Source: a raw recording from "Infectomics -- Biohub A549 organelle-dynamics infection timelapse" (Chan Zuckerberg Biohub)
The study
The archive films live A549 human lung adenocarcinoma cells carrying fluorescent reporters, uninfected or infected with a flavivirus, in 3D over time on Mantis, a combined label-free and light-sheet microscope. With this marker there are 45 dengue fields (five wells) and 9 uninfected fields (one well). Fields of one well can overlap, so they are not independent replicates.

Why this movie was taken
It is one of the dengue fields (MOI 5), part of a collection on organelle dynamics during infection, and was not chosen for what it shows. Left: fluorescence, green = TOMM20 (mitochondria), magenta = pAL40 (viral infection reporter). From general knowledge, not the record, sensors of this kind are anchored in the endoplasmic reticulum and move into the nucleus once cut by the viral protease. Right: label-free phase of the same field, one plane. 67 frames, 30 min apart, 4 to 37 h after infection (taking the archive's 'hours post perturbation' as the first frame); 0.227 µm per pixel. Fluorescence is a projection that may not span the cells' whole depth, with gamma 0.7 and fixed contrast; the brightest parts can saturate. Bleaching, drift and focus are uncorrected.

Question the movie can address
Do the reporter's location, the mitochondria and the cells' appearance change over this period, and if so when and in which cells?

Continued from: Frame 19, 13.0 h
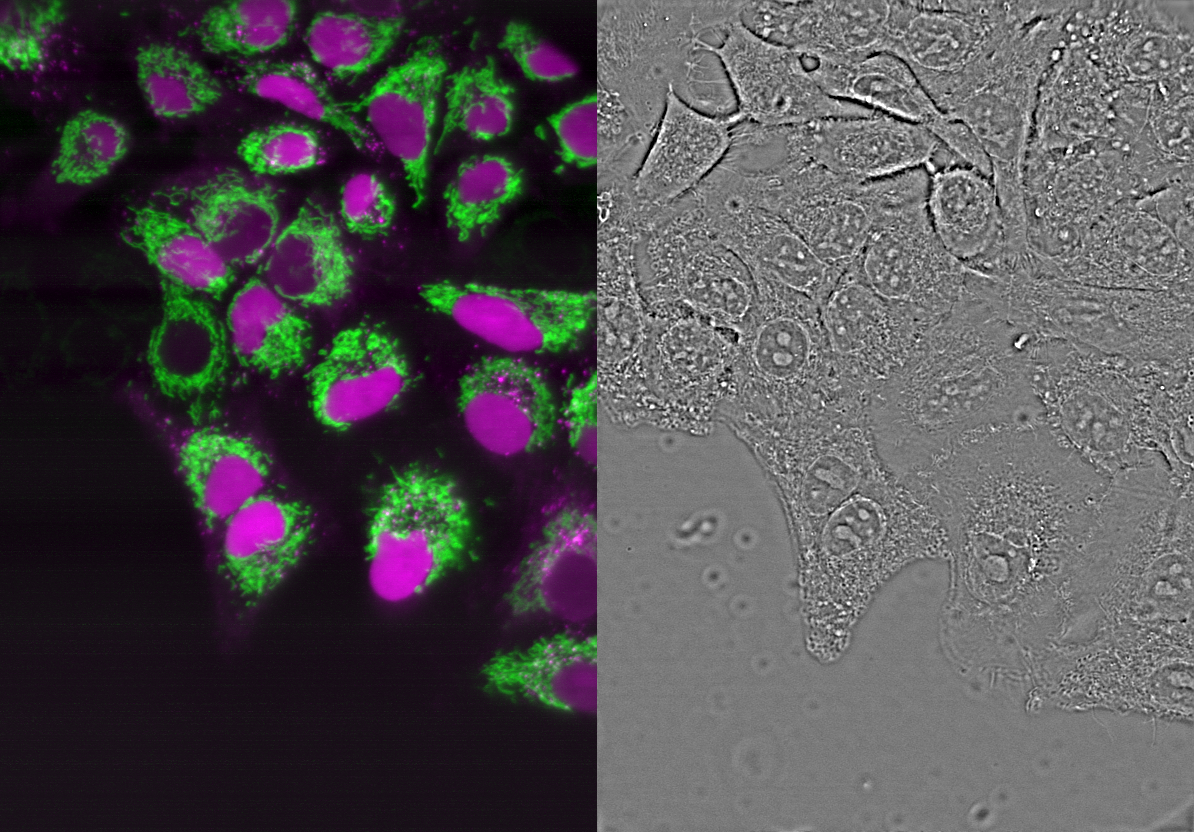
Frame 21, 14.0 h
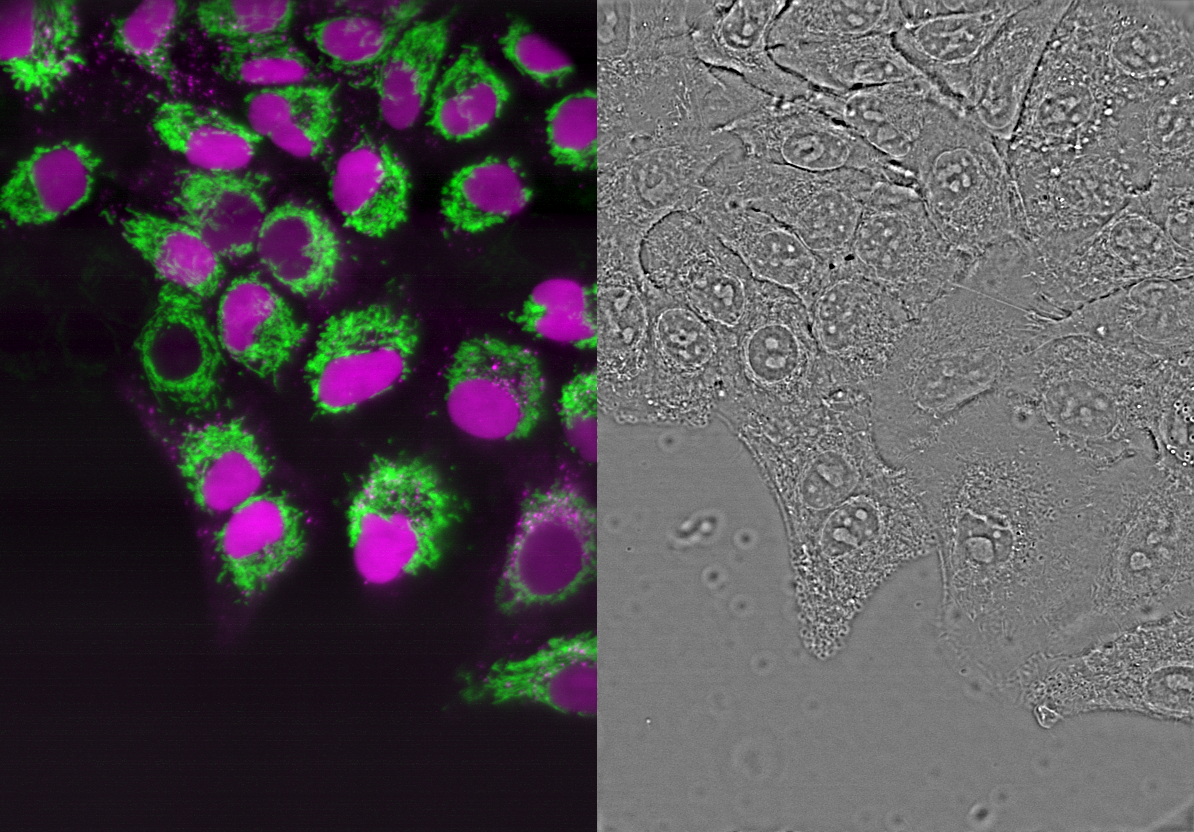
The recent daughters are rebuilding interphase architecture, and their nuclei keep refilling with pAL40. The left daughter of the upper-left division shows it best: a small, dimly marked nucleus at 13.0 h is large and bright by 13.5 h, as the cell respreads. The elongated cell's daughters likewise enlarge bright nuclei and lengthen their mitochondria into perinuclear filaments. By contrast, the central pair born by 11.5 h stays dim despite having re-formed nuclei, further favouring a smaller soluble pool over delayed import. Whether protease activity or expression sets that difference remains unresolved.

The 11.0 h pair continues to separate: the right-hand cell pulls in its long process by 14.0 h, leaving thin retraction fibres, while reporter stays nuclear. This looks like migration, not nuclear-envelope breakdown. Its sister's clumped mitochondria loosen back into filaments, so the remodelling hint at 13.0 h did not persist. Nuclear pAL40 in the droplet-containing cell is levelling off, perhaps as cleavage and turnover approach balance or ER reporter runs low. The pAL40-poor nucleus stays dark, and widespread cell damage is still absent.

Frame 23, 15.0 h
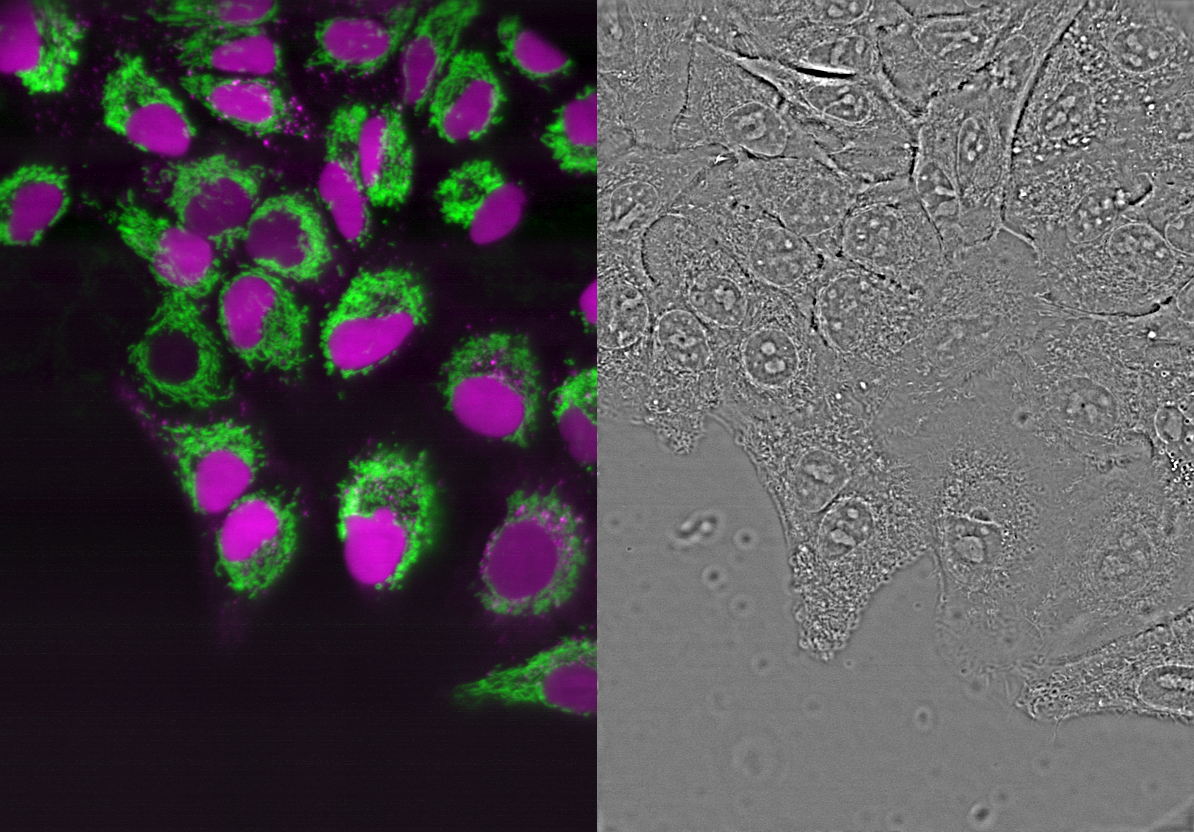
The cells spend this hour crawling and rearranging rather than dividing: none clearly completes a new mitosis, and bright nuclei keep their pAL40, so their envelopes probably remain closed. Above the dim central pair, two bright cells press side by side by 14.5 h, their nuclei narrowing together, then slide past each other by 15.0 h. Although this resembles a newborn pair, both were already separate at 14.0 h. At the upper left, neighbouring cells also trade places, and the right-hand cell of the 11.0 h pair migrates almost out of view.

To the right of the sliding cells, one cell's nucleus moves to the side and its mitochondria gather into a compact ring beside it. Migration-related repositioning could explain this; viral remodelling would need persistence or spread.

The central pair stays dim and the pAL40-poor nucleus dark, so reporter differences between cells persist. Most mitochondria remain filamentous, even beside bright nuclei, and phase shows no widespread injury.

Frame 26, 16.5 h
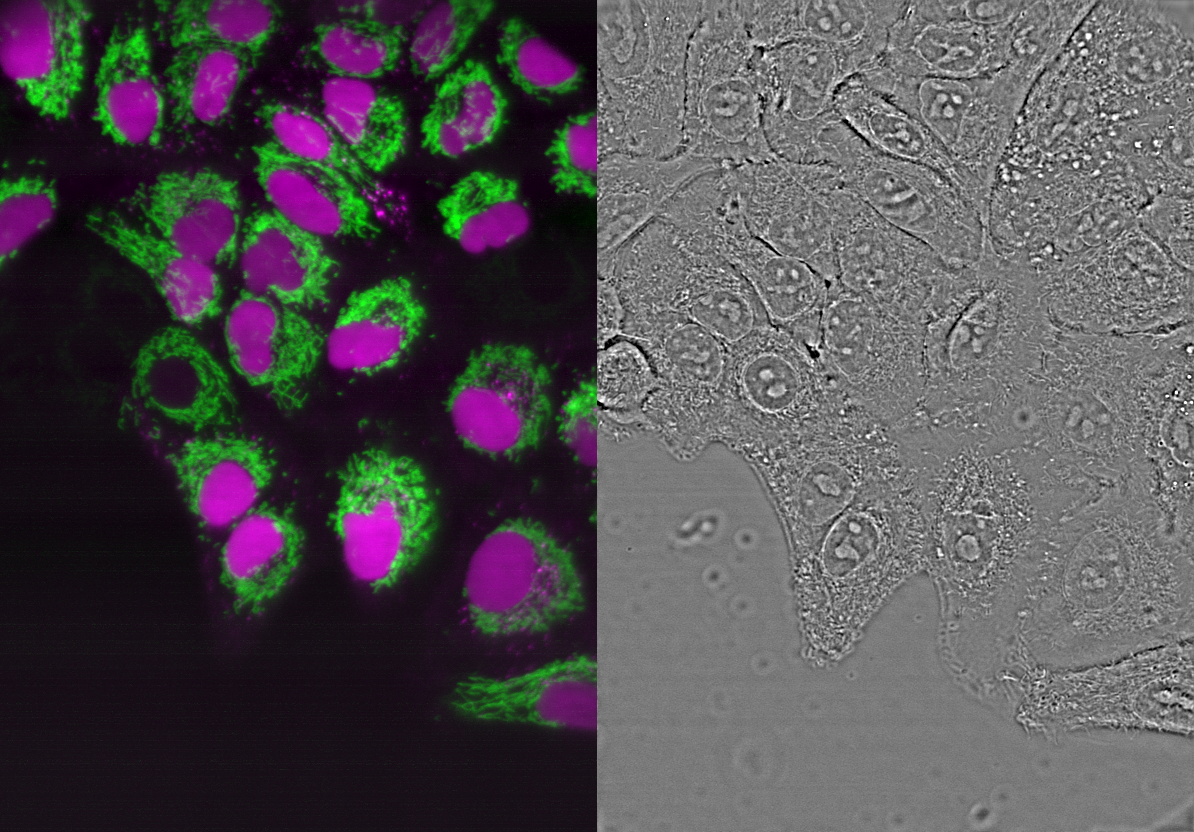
Nuclear reporter is now climbing in cells that had lagged, without mitosis to move it. The large flat cell near the free edge at the right shows this best: pAL40 rises at each step from 15.0 to 16.5 h and its nucleus stays intact. The nucleus also narrows somewhat, which could concentrate signal, but the dim central pair brightens too, by about half between 15 and 16 h, without such narrowing. Both support progressive protease cleavage that simply started later or ran slower in these cells. The pAL40-poor nucleus stays dark.

The cell with the compact mitochondrial ring keeps it, and its nucleus is notched beside the ring from 15.5 h. The feature has therefore persisted, but crowded organelles or cell shape could cause it as readily as viral replication membranes. A cell near the upper right, also with an indented nucleus, now sits among more refractile vesicles.

A bright cell migrates between the two sliding cells, drawing long parallel mitochondria and pAL40 puncta into its tail. An unlabelled cell rounds at the left edge, possibly for mitosis. Other mitochondria remain largely filamentous.

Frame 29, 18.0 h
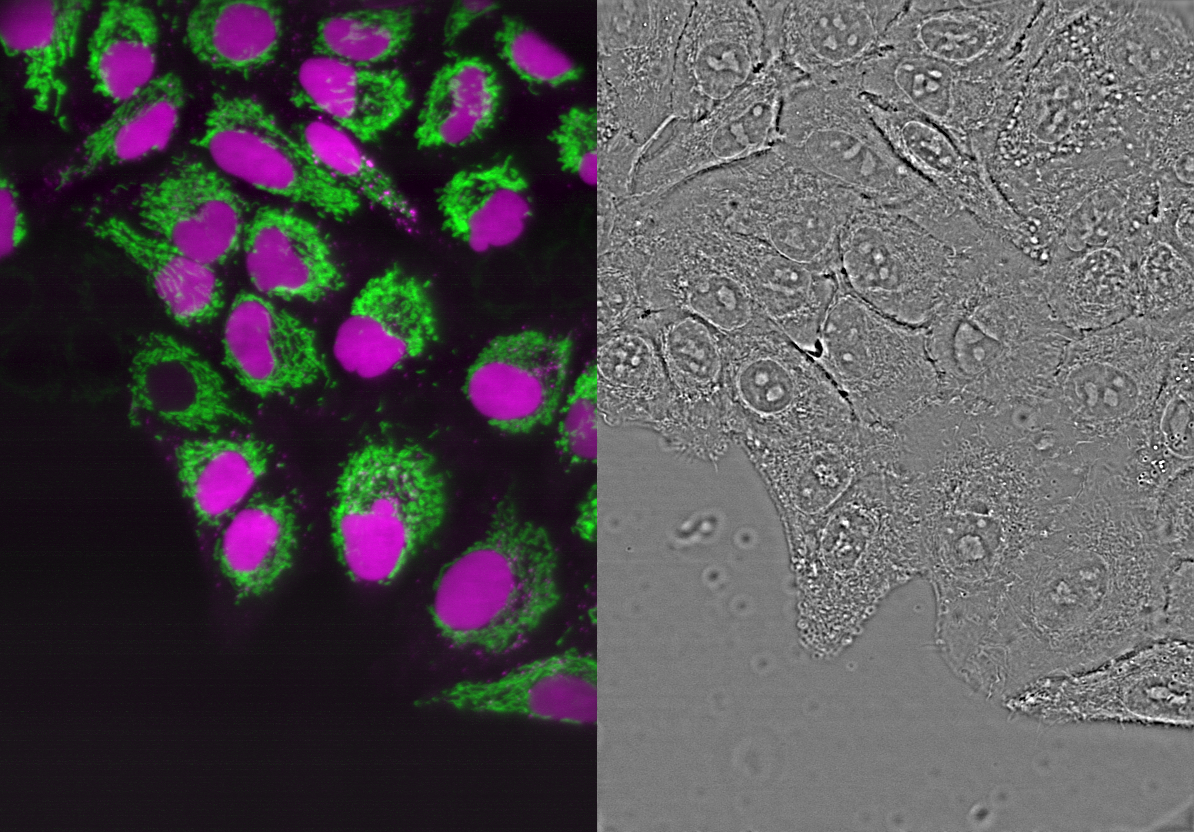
Protease reporting keeps spreading while the cells crawl and cycle. The large flat cell near the free edge gains more nuclear pAL40 through 18.0 h, and so does the cell above it, whose juxtanuclear puncta are lost from view as its nucleus shifts. The central pair, dim since birth, now nearly catches up: its nuclear pAL40 has more than doubled since 15 h and is close to that of the flat cell. None passes through mitosis, which supports continuing cleavage and shows that the pair was delayed rather than unable to report. The pAL40-poor nucleus stays dark.

Nuclear indentation beside a mitochondrial mass is now evident in several cells, including the droplet-containing cell. One nucleus to the right of the central group goes from elongated to rounded and lobed, while its mitochondria clump by 17.5 h and partly open again. Perinuclear flavivirus membranes can indent nuclei in other work, but crowding or the centrosomal region remains possible.

A nearly unlabelled cell is spherical at 17.0 h and has probably left two flat daughters by 18.0 h. One upper bright cell elongates as it migrates toward the upper left, mitochondria aligned along its process. Mitochondria remain largely filamentous.

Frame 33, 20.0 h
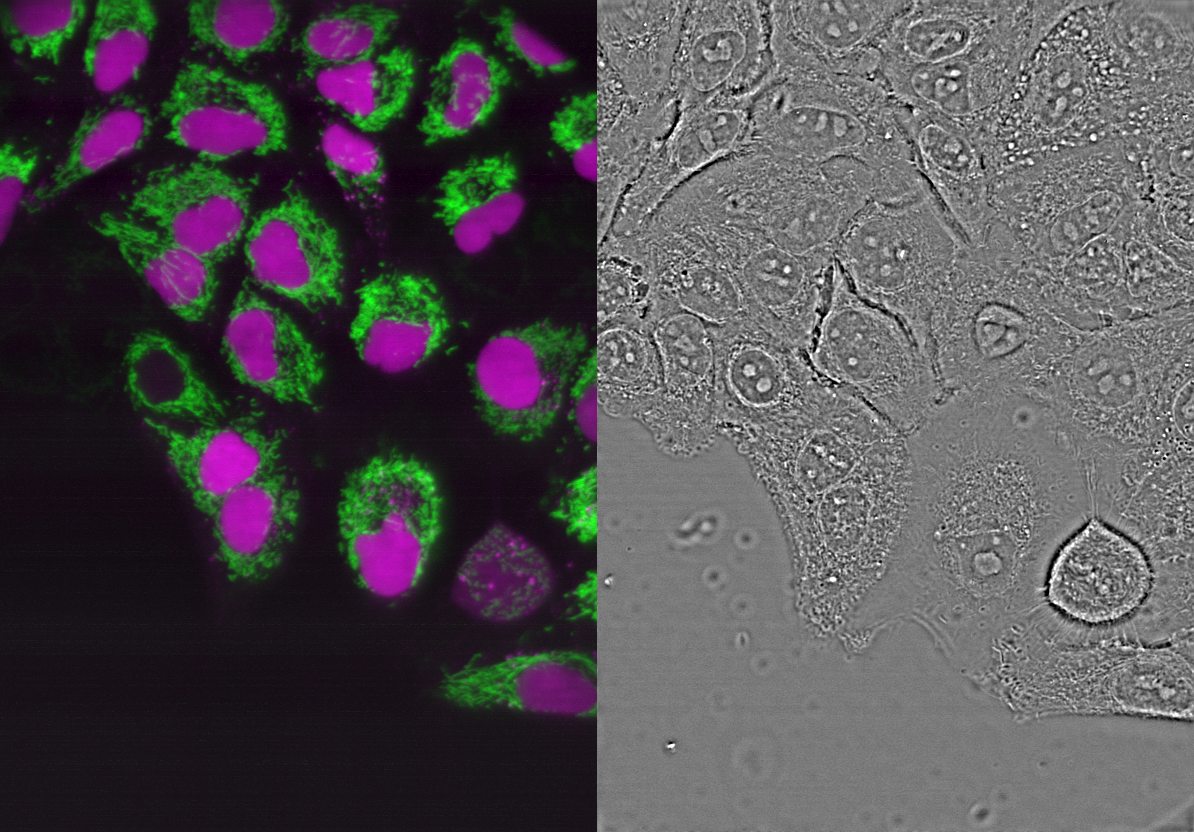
The large flat cell near the free edge, whose nuclear reporter had climbed steadily, now appears to enter mitosis. It begins drawing in its margins by 19.5 h with its nucleus still bright, and by 20.0 h it is a near-sphere on retraction fibres, with pAL40 dispersed and short TOMM20 pieces scattered through it. This matches earlier divisions, so nuclear-envelope breakdown is likelier than death, although daughters are not yet visible. If its signal does report protease, that activity has not blocked mitotic entry. The tapered cell below broadens its leading edge, perhaps into the vacated space.

Other bright cells remodel without dividing. The upper migrating cell withdraws its tail, gathering its pAL40 puncta toward the nucleus. The lobed nucleus right of the central group becomes smoother under its mitochondrial cap, so that indentation was partly reversible, favouring mechanical crowding. By contrast, the compact ring's neighbouring nucleus stays bent, and the droplet-containing cell keeps a mitochondria-poor, pAL40-containing zone beside its nucleus. The pAL40-poor nucleus stays dark, and mitochondria remain mostly filamentous.

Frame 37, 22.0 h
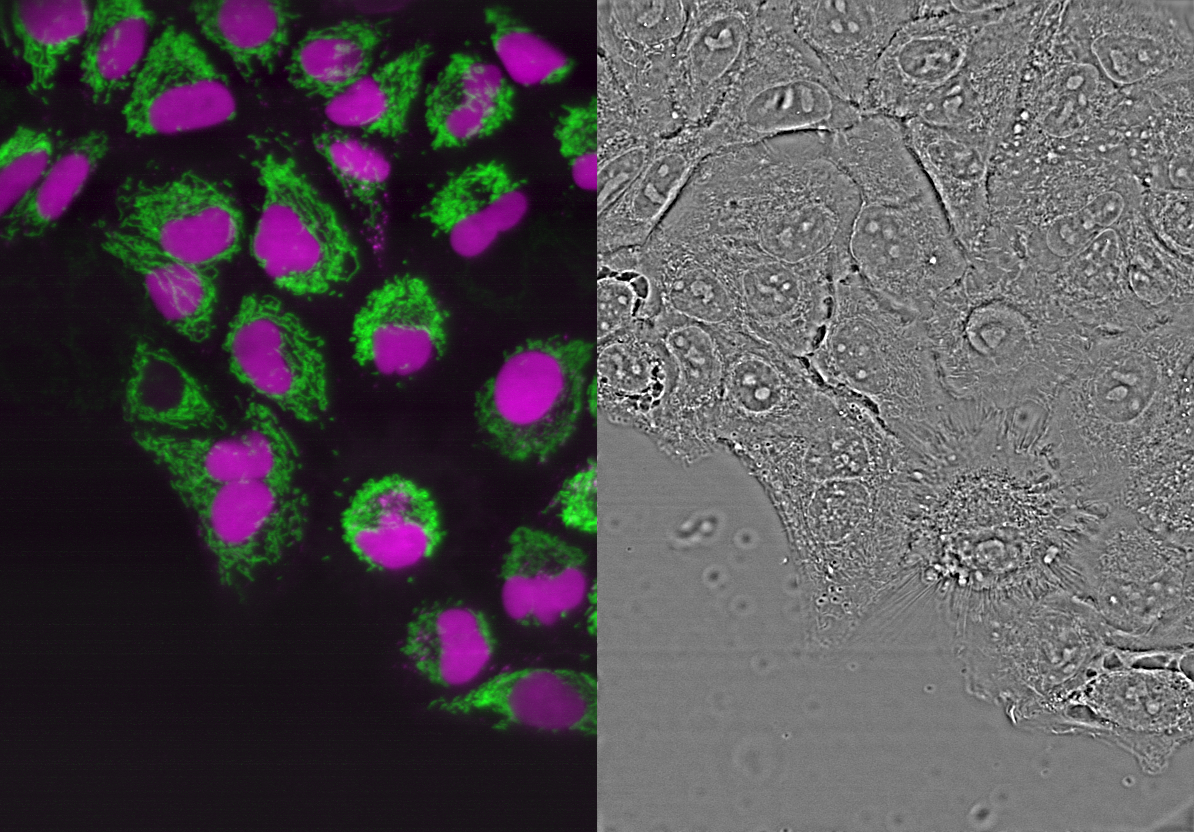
The droplet-containing cell, the first to show bright nuclear pAL40, abruptly contracts. Coarse granules gather around its nucleus from 20.5 h while it stays broadly spread; by 22.0 h its body pulls inward, leaving radiating retraction fibres, while its mitochondria pack tightly and its nucleus shortens. pAL40 remains nuclear, so the envelope is probably still closed. Early mitotic rounding is possible, but so is early infection-related injury; daughters would favour mitosis, persistent shrinkage or blebbing damage.

Vacuolation begins in other cells. A nearly unlabelled cell at the left edge gains clustered, phase-dark, thin-walled compartments from about 20 h, and its neighbour below and the tapered cell at the free edge follow by 21.5 h. Dilated ER or swollen endosomes could form them, though some in the tapered cell may be gaps left by retraction.

The rounded cell near the free edge did divide: two daughters are present by 20.5 h with pAL40 back in their nuclei, so bright reporter does not preclude completing mitosis. By 22.0 h both nuclei are indented beside their mitochondria. Notches can therefore form within about 1.5 h of birth, favouring organelle crowding or the centrosomal region over slow viral membrane build-up. The pAL40-poor nucleus stays dark.

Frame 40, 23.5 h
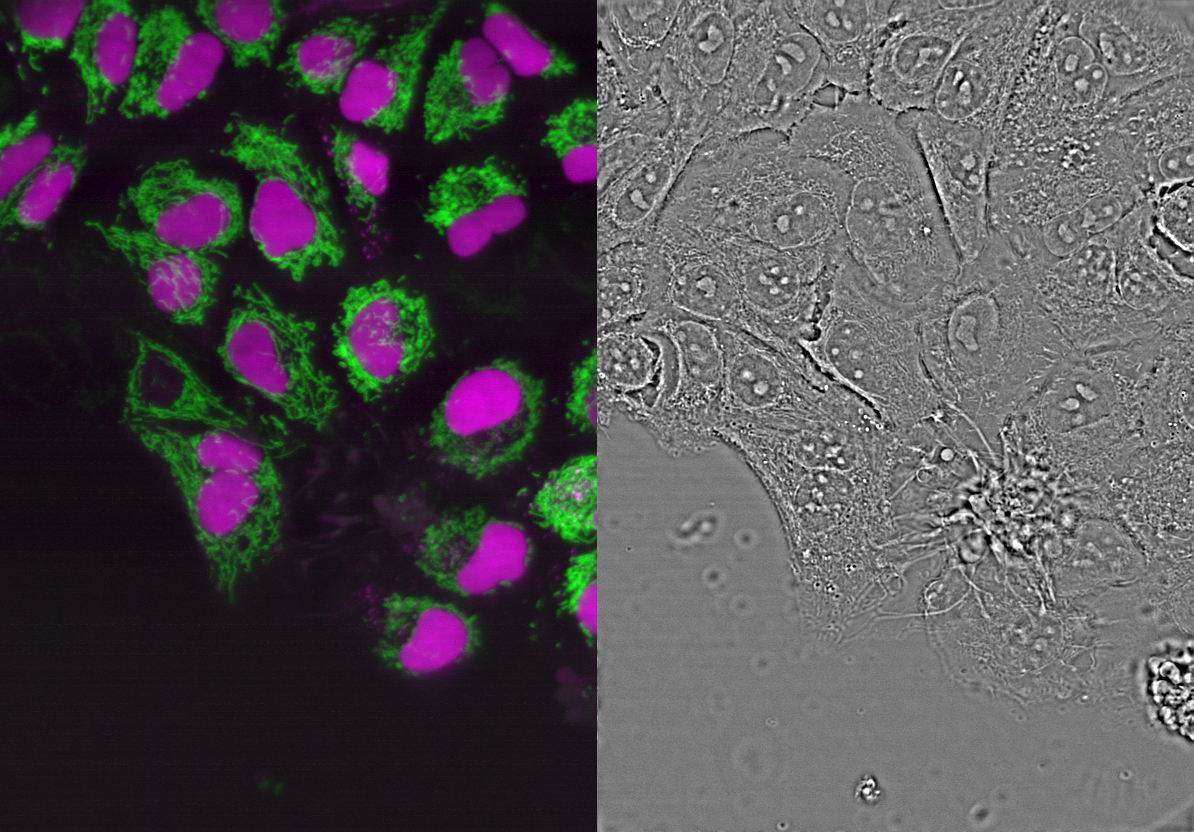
The droplet-containing cell dies, ruling out the mitotic rounding considered at 22.0 h. By 22.5 h it has collapsed into a blebbing mass on long retraction fibres, its concentrated nuclear pAL40 is gone, and TOMM20 is reduced to a few rounded fragments. No daughters form, and by 23.5 h these fragments have nearly vanished. Blebbing fits apoptosis, but losing soluble reporter within 30 min suggests the plasma membrane also became leaky, through secondary necrosis or another lytic death; the remnant rising out of the imaged depth could add to the loss.

The tapered cell at the free edge follows even faster. Its vacuoles had faded and it was spread with filamentous mitochondria at 23.0 h, yet it is a blebbing mass with almost no fluorescence by 23.5 h. Vacuolation therefore preceded this death by about 1.5 h without leading straight into it. Its nuclear pAL40 was only moderate, so reporter brightness alone does not predict death, and a viral cause remains unproven.

The daughters beside the first corpse crawl toward it with bright, indented nuclei. Above it, a compact mitochondrial cap reopens around the nucleus, so that clustering was reversible. The pAL40-poor nucleus stays dark.

